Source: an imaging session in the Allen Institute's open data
# Layer 6 feedback neurons in a running mouse: cells for the pattern, for the blank screen and for the moment between

The neurons that send signals from visual cortex back to the thalamus have a reputation for near silence. In this mouse, which ran for an hour almost without a pause, four in five of the visible ones answered a moving pattern, and they rarely missed it. When the pattern vanished, a minority took over. Some stayed active for as long as the screen was blank. Eight fired together after a slow pattern ended, and ten different cells fired after a fast one. Four neurons also appear to have been caught at both ends, cell body and distant dendrite, and their dendrites produced large calcium events mainly when there was little or nothing to see.

## The cells and the experiment

Corticothalamic neurons lie in layer 6, the deepest layer of cortex. Each sends a long apical dendrite up toward the middle layers and an axon down to the thalamus. There it excites both the relay cells that carry vision to cortex and the inhibitory cells that restrain them. Other work shows that this feedback raises the gain of thalamic responses to movies, with mixed effects for striped patterns (Spacek and colleagues, eLife, 2022). These neurons also recruit inhibitory cells that suppress the cortex above them (Bortone and colleagues, Neuron, 2014). Which of them are active therefore matters to both ends of the loop.

Here the Ntsr1-Cre line placed the calcium indicator jGCaMP8s in these neurons in an eight-month-old male mouse. Six planes of primary visual cortex, each 400 µm wide, were imaged 14 times a second. The three lower planes held 258 cell bodies. The three upper planes, about 300 µm higher, held a mesh of fine processes. The cell bodies were logged at depths of 331 to 433 µm, far too shallow for normal layer 6. Either the depths were not measured from the surface or this cortex was unusually thin, so the cells' identity rests on their genetic label and shape.

The mouse had no task. It saw 1,092 drifting gratings (moving stripes) in eight directions, each for two seconds with a one-second gap, and 28 blank trials. Blocks varied either contrast, from 5 to 80%, or drift rate, from 1 to 15 cycles per second (Hz). Six minutes of grey screen divided the hour. The responses show that the stimulus log ran one second late, and all times here allow for that. The mouse ran at a median 28 cm/s and covered about a kilometre, so everything below describes a running animal. Response sizes are percentage changes in fluorescence, an indirect measure of firing.

## Most cells are selective and very dependable

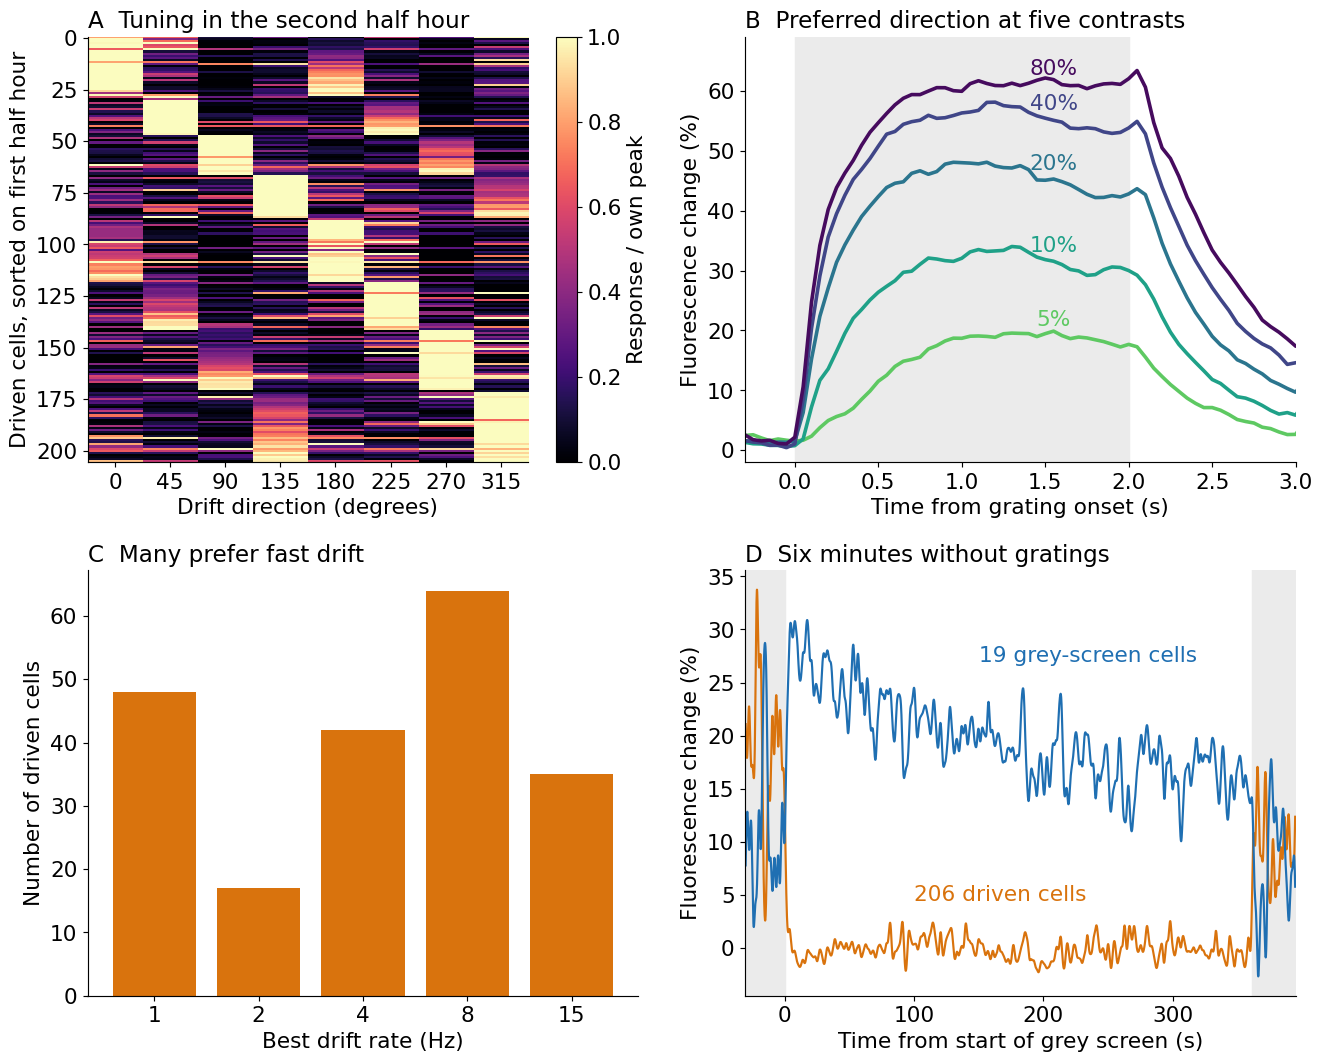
Gratings drove 206 of the 258 cells (80%), in the sense that a cell's best grating in either half of the session also excited it in the other half. That grating raised fluorescence by a median 64% and gave a detectable response on 94% of presentations. Across all cells, the identity of the grating accounted for a median 77% of the variation between trials, against 8% by chance. The glow of surrounding fibres, called neuropil, does not explain this: 188 cells remained driven with all of it subtracted.

The cells were narrowly tuned (panel A). A turn of 45° cut the typical response to a quarter, and a turn of 90° cut it to 7%. Of the driven cells, 42% favoured one direction over its opposite by at least two to one. Neighbours were no more likely than distant cells to share an orientation.

They were also sensitive. The typical cell gave half its full response at 10% contrast and about a quarter at 5%. Faint gratings took longer to act, reaching half height in 0.48 s at 5% contrast against 0.14 s at 80% (panel B). The population's activity identified the direction of a single 5% grating 86% of the time, where chance is 12.5%. It identified all 979 stronger gratings correctly. Nearly half the driven cells (99) responded best at 8 or 15 Hz (panel C), although their preference for rate was broad.

In anaesthetised mice, corticothalamic cells are sharply tuned but fire only about 0.1 spikes per second (Vélez-Fort and colleagues, Neuron, 2014). The tuning here matches that report, but the dependability does not. Waking and running may hold the cells near threshold, so that tuned input reliably becomes output. This mouse offered no rest for comparison. Silent cells are also easily missed in images, so 80% is likely to overstate the share of the whole layer.

## The driven cells share little besides the stimulus

The strength of the whole population's response to strong gratings varied by only about 9% from trial to trial. It was about 4% greater at 34 cm/s than at 22 cm/s, and its link to speed was no stronger than chance. Any boost from running may already have been complete at these speeds.

Cells preferring the same direction did fluctuate together a little. Their correlation, beyond what the present and previous gratings explained, was 0.07, against 0.03 for cells with perpendicular preferences. It hardly weakened beyond 200 µm. On the grey screen, when these cells were nearly silent, the difference disappeared. Common visual input is a plausible source, with no sign of assemblies that ignite by themselves.

About half of the variation in the population's strength was a slow wander over the hour. Responses began about 15% below their average, were 8% above it just before the long grey screen and 14% above just after, and ended 9% below. This wander could conceal or mimic contrast adaptation. The same 1 Hz, high-contrast grating drew a 16% smaller response among strong gratings than among mostly weaker ones in the second half hour, but an equal response in the first.

## A minority is active for as long as the screen is blank

Nineteen cells (7%) were suppressed by most or all strong gratings. Their fluorescence fell about 20 percentage points below its level on blank trials, and even 5% contrast produced over a quarter of that fall. Four of them were nevertheless excited by particular gratings. The count depends on how much neuropil is removed, ranging from 8 with none to roughly 30 or 40 with all of it. Because the neuropil brightens during gratings, the eight that dim with none removed are secure.

The six-minute grey screen showed what these cells do when left alone (panel D above). The driven cells fell quiet, and all 19 suppressed cells became more active than they had been during strong gratings. As a group, these grey-screen cells rose within seconds and stayed up until the gratings returned. They sagged from 26% above baseline in the first minute to 16% in the last, with 17 of the 19 declining. Running speed changed little over that time, and the surrounding neuropil stayed flat.

Activated and suppressed corticothalamic cells have been described before (Augustinaite and Kuhn, Current Biology, 2020). A plausible mechanism is steady nonvisual excitation, opposed by inhibition pooled from neighbours of every orientation. Corticothalamic cells do receive substantial input from retrosplenial and higher visual cortex, which could supply the excitation (Vélez-Fort and colleagues). The slow sag may be recovery from half an hour of stimulation, or a drift in arousal. In either case, a blank screen changes which cells are active in this pathway and does not switch it off.

## Two sets of cells report what kind of motion just ended

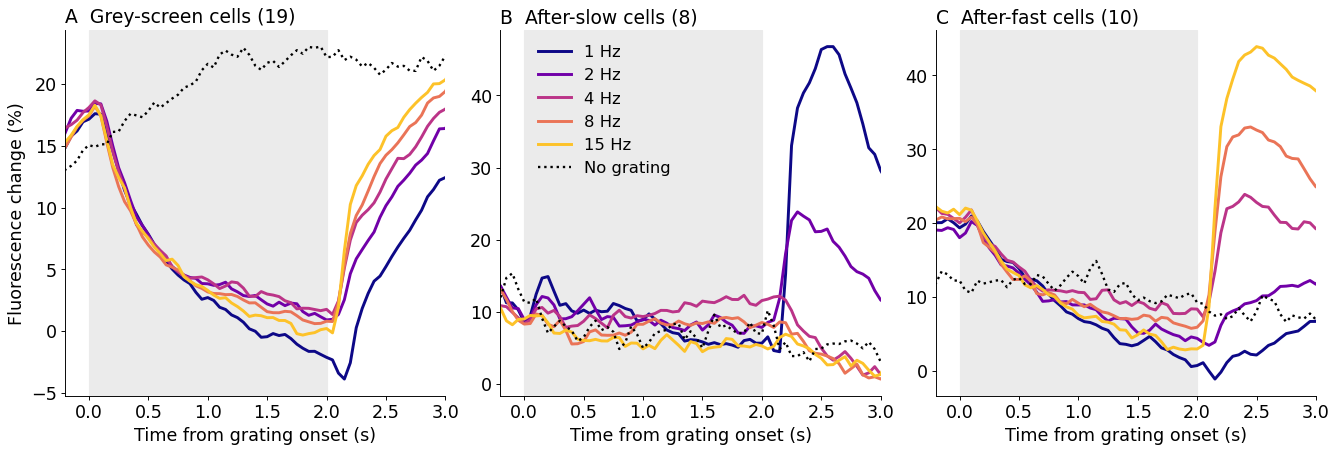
The grey-screen cells were suppressed about equally at every drift rate and climbed back once the grating ended (panel A). Eighteen cells did something more specific. They rose above both their level during the grating and their level on blank trials, in both halves of the session. They formed two groups with no member in common, although about half were also driven by particular gratings.

Eight "after-slow" cells fired when a strong, slow grating disappeared (panel B). Over the rest of the gap they averaged about 40% above blank trials after 1 Hz, 14% after 2 Hz, and nothing after 4 Hz or faster. They needed high contrast: a 20% grating, which gave the driven cells three quarters of their full response, left almost no trace in them. The two most extreme cells rose by about 80% after slow gratings and by 4% or less after fast ones.

Ten "after-fast" cells did the reverse (panel C). They rose by 33% after 15 Hz, 23% after 8 Hz and 14% after 4 Hz, and stayed slightly below their blank level after 1 Hz. They were also quicker, reaching half height 0.16 s after the grating ended, against 0.24 s for the after-slow cells. Three of them were also grey-screen cells.

Cells picked out in one half of the session kept these preferences in the other, and most members of both groups stood out even with no neuropil removed. The screen was the same grey in every gap, so these cells briefly signal the rate of the vanished motion. The after-fast group responded about equally after all directions. The after-slow cells were also broadly tuned: one responded to a single orientation while the grating was on, yet fired after all eight directions. But they shared one weak direction (180°), after which they rose by only 18%, against 43% after the other seven.

Simple release from inhibition does not fit well. The after-fast cells were pushed down at least as far by slow gratings as by fast ones, yet rebounded only after fast ones. The after-slow cells were on average barely suppressed at all. Nor do they match the cortical neurons that fire when a drifting grating suddenly freezes, which respond most at their preferred orientation (Muzzu and Saleem, Cell Reports, 2021). One guess is that slow and fast gratings tire different input channels, leaving opposite imbalances when they stop. Slow, strong stripes could also leave a brief retinal afterimage that fast stripes would not.

## The after-slow cells fire together, following a pause

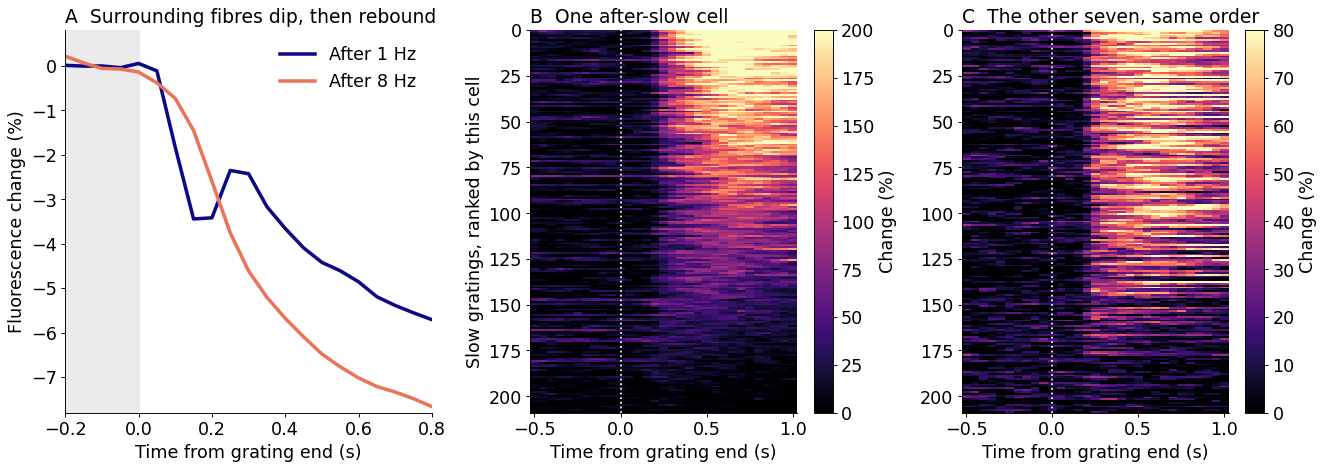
The end of a slow grating was felt throughout the labelled fibres. After an 8 Hz grating, the neuropil faded smoothly. After a 1 Hz grating it dropped abruptly, losing more than half its remaining response within 0.15 s, and then rebounded at 0.25 to 0.30 s (panel A). The after-slow cells switched on with that rebound. The deeper the dip on a given trial, the more strongly they fired (correlation 0.45).

Unlike the driven cells, they were erratic, and they were erratic together (panels B and C). The group gave no detectable response after about a quarter of the 209 strong, slow gratings: 56% of those in the weak direction and 18% of the rest. For repeats of the same grating, the correlation between members averaged 0.46. Random sets of eight cells averaged 0.04, and none of 5,000 such sets came close to the group. The members lay in all three lower planes and up to 390 µm apart, too far for light from one to contaminate the rest. Their partnership belonged to this moment: the correlation was 0.15 during the grating and about zero on the long grey screen.

The two groups also opposed each other. On trials when the after-slow cells fired strongly, the after-fast cells sank lower (correlation −0.28 between pairs of cells). The after-fast cells formed no such team after their own gratings, correlating at only 0.06.

Behaviour played some part. The after-slow response averaged 47% when the mouse slowed at the end of the grating and 32% when it sped up. But slowing did not recruit these cells after fast gratings, or on 56 occasions during the grey screen. Their mutual correlation was still 0.43 with speed accounted for, and 0.30 with the neuropil accounted for as well.

A pause followed by a synchronous rebound is what thalamic relay cells are known to produce after inhibition. These eight cells may be the ones most strongly connected to such a rebound, though a cortical origin is equally open. Eye movements were not measured. They could decide on which trials the event occurs, and might explain the weak direction.

## Four neurons seen at both ends

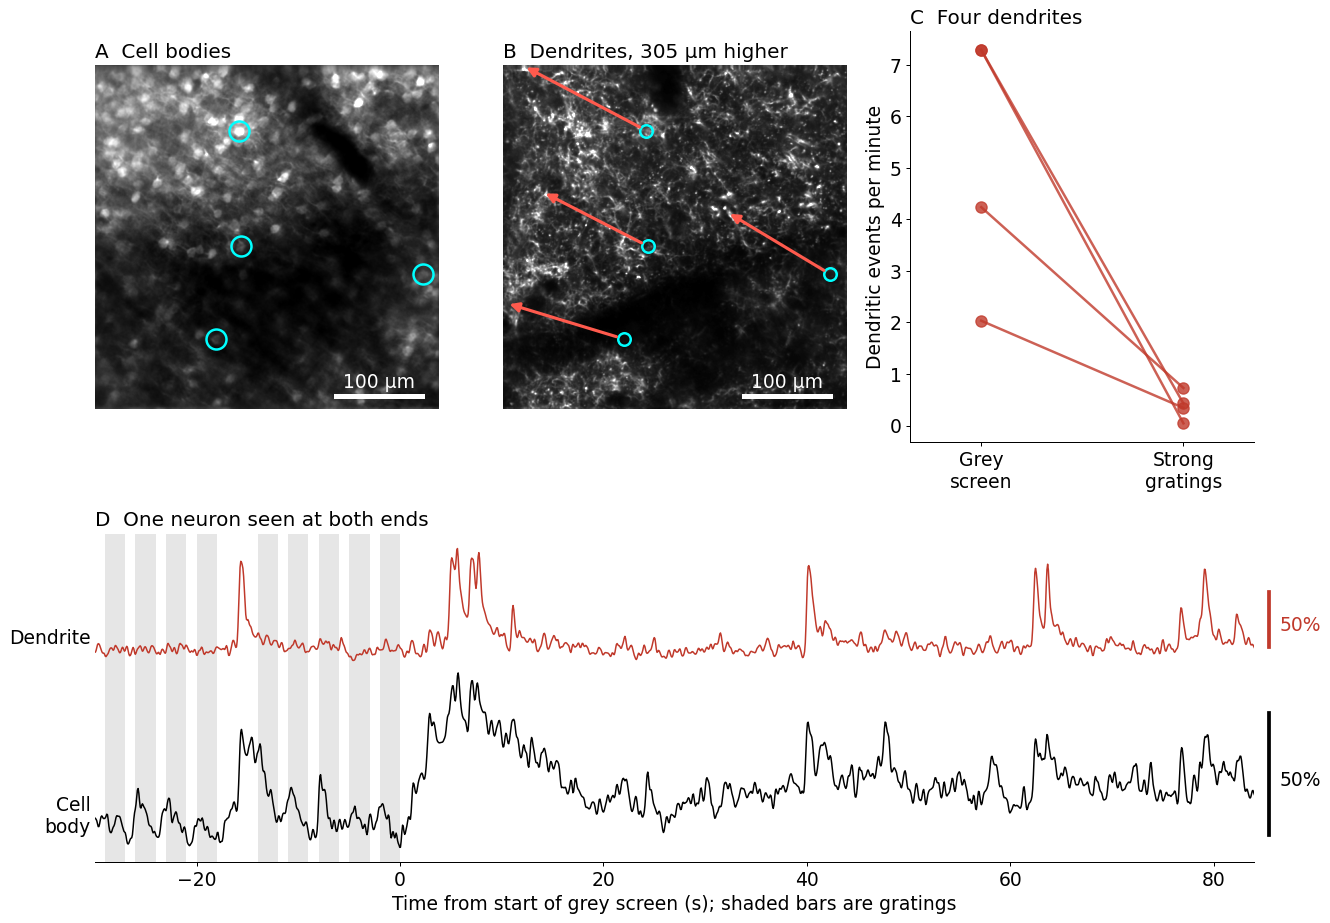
Four cell bodies each had a partner among the processes 280 to 305 µm above them. Their rapid fluctuations, apart from the average stimulus response, correlated at 0.25 to 0.44, while no other cell body matched those processes better than 0.11. All four partners were displaced sideways by 134 to 157 µm, in the same direction to within 14° (panels A and B; arrows run from cell body to partner). Parallel apical dendrites, tilted about 25° from the microscope's axis, would give just this picture. Light leaking between planes would give no displacement. One of the dendrites could be followed through all three upper planes. These are very probably single neurons, although the connecting trunks were not traced.

The dendrites produced large, abrupt events (panel D). Of 759 such events, 78% coincided with a detectable jump at the cell body, where chance would give about 7%. In the other direction, the dendrite joined 76% of the largest jumps at the cell body. Sustained activity, by contrast, barely reached it. One of the four cell bodies was held about 90% above baseline by fast gratings in its preferred direction, while its dendrite, whose events reached about 200%, stayed at 6%.

This suggests a threshold, with bursts of spikes igniting a regenerative dendritic spike that steadier firing cannot. In rat brain slices, layer 6 dendrites generate such spikes, and a spike from the cell body lowers their threshold (Ledergerber and Larkum, PLoS One, 2012). In layer 5 neurons of awake mice, too, some activity at the cell body fails to reach the distant dendrite (Francioni and colleagues, eLife, 2019). Calcium alone cannot show at which end an event began.

The surprise is when the events occurred. The four dendrites produced 2.0 to 7.3 events per minute on the grey screen, and only 0.04 to 0.7 during gratings of 40% contrast or more, a thirteenfold drop overall (panel C). The faintest gratings left the overall rate intact, and about half of all events fell in the one-second gaps. All four cell bodies ranked among the 27 cells that most favoured the grey screen over the average strong grating. Their own large jumps all but vanished during strong gratings, which may therefore act mainly by preventing bursts. Too few jumps remained to tell whether the dendrite is blocked as well.

The driven majority was hard to see from above. Of 85 sampled patches of processes, only 9 brightened with strong gratings, and 11 dimmed. Driven cells may fire steadily without often igniting their dendrites, although removing the light that leaks between planes could also have erased a diffuse response. A fifth, weaker match with the same displacement did belong to a strongly driven cell. Its dendrite shared the cell body's preferred direction but responded only at 1 and 2 Hz, while the cell body responded at every rate. Cells that burst are also the easiest to match, so four neurons cannot establish a rule.

## What the thalamus may hear

In this one running mouse, the corticothalamic population carried different messages in partly overlapping sets of cells. A large, steady majority reported orientation and direction, even for very faint or very fast patterns. A small minority reported that the screen was empty, and the clearest dendritic events also came when it was empty or nearly so. Two smaller groups marked the end of motion and whether it had been slow or fast. The recording did not follow their axons. Whether these groups reach different thalamic targets, and whether they keep their roles when the mouse stands still, remains unknown.

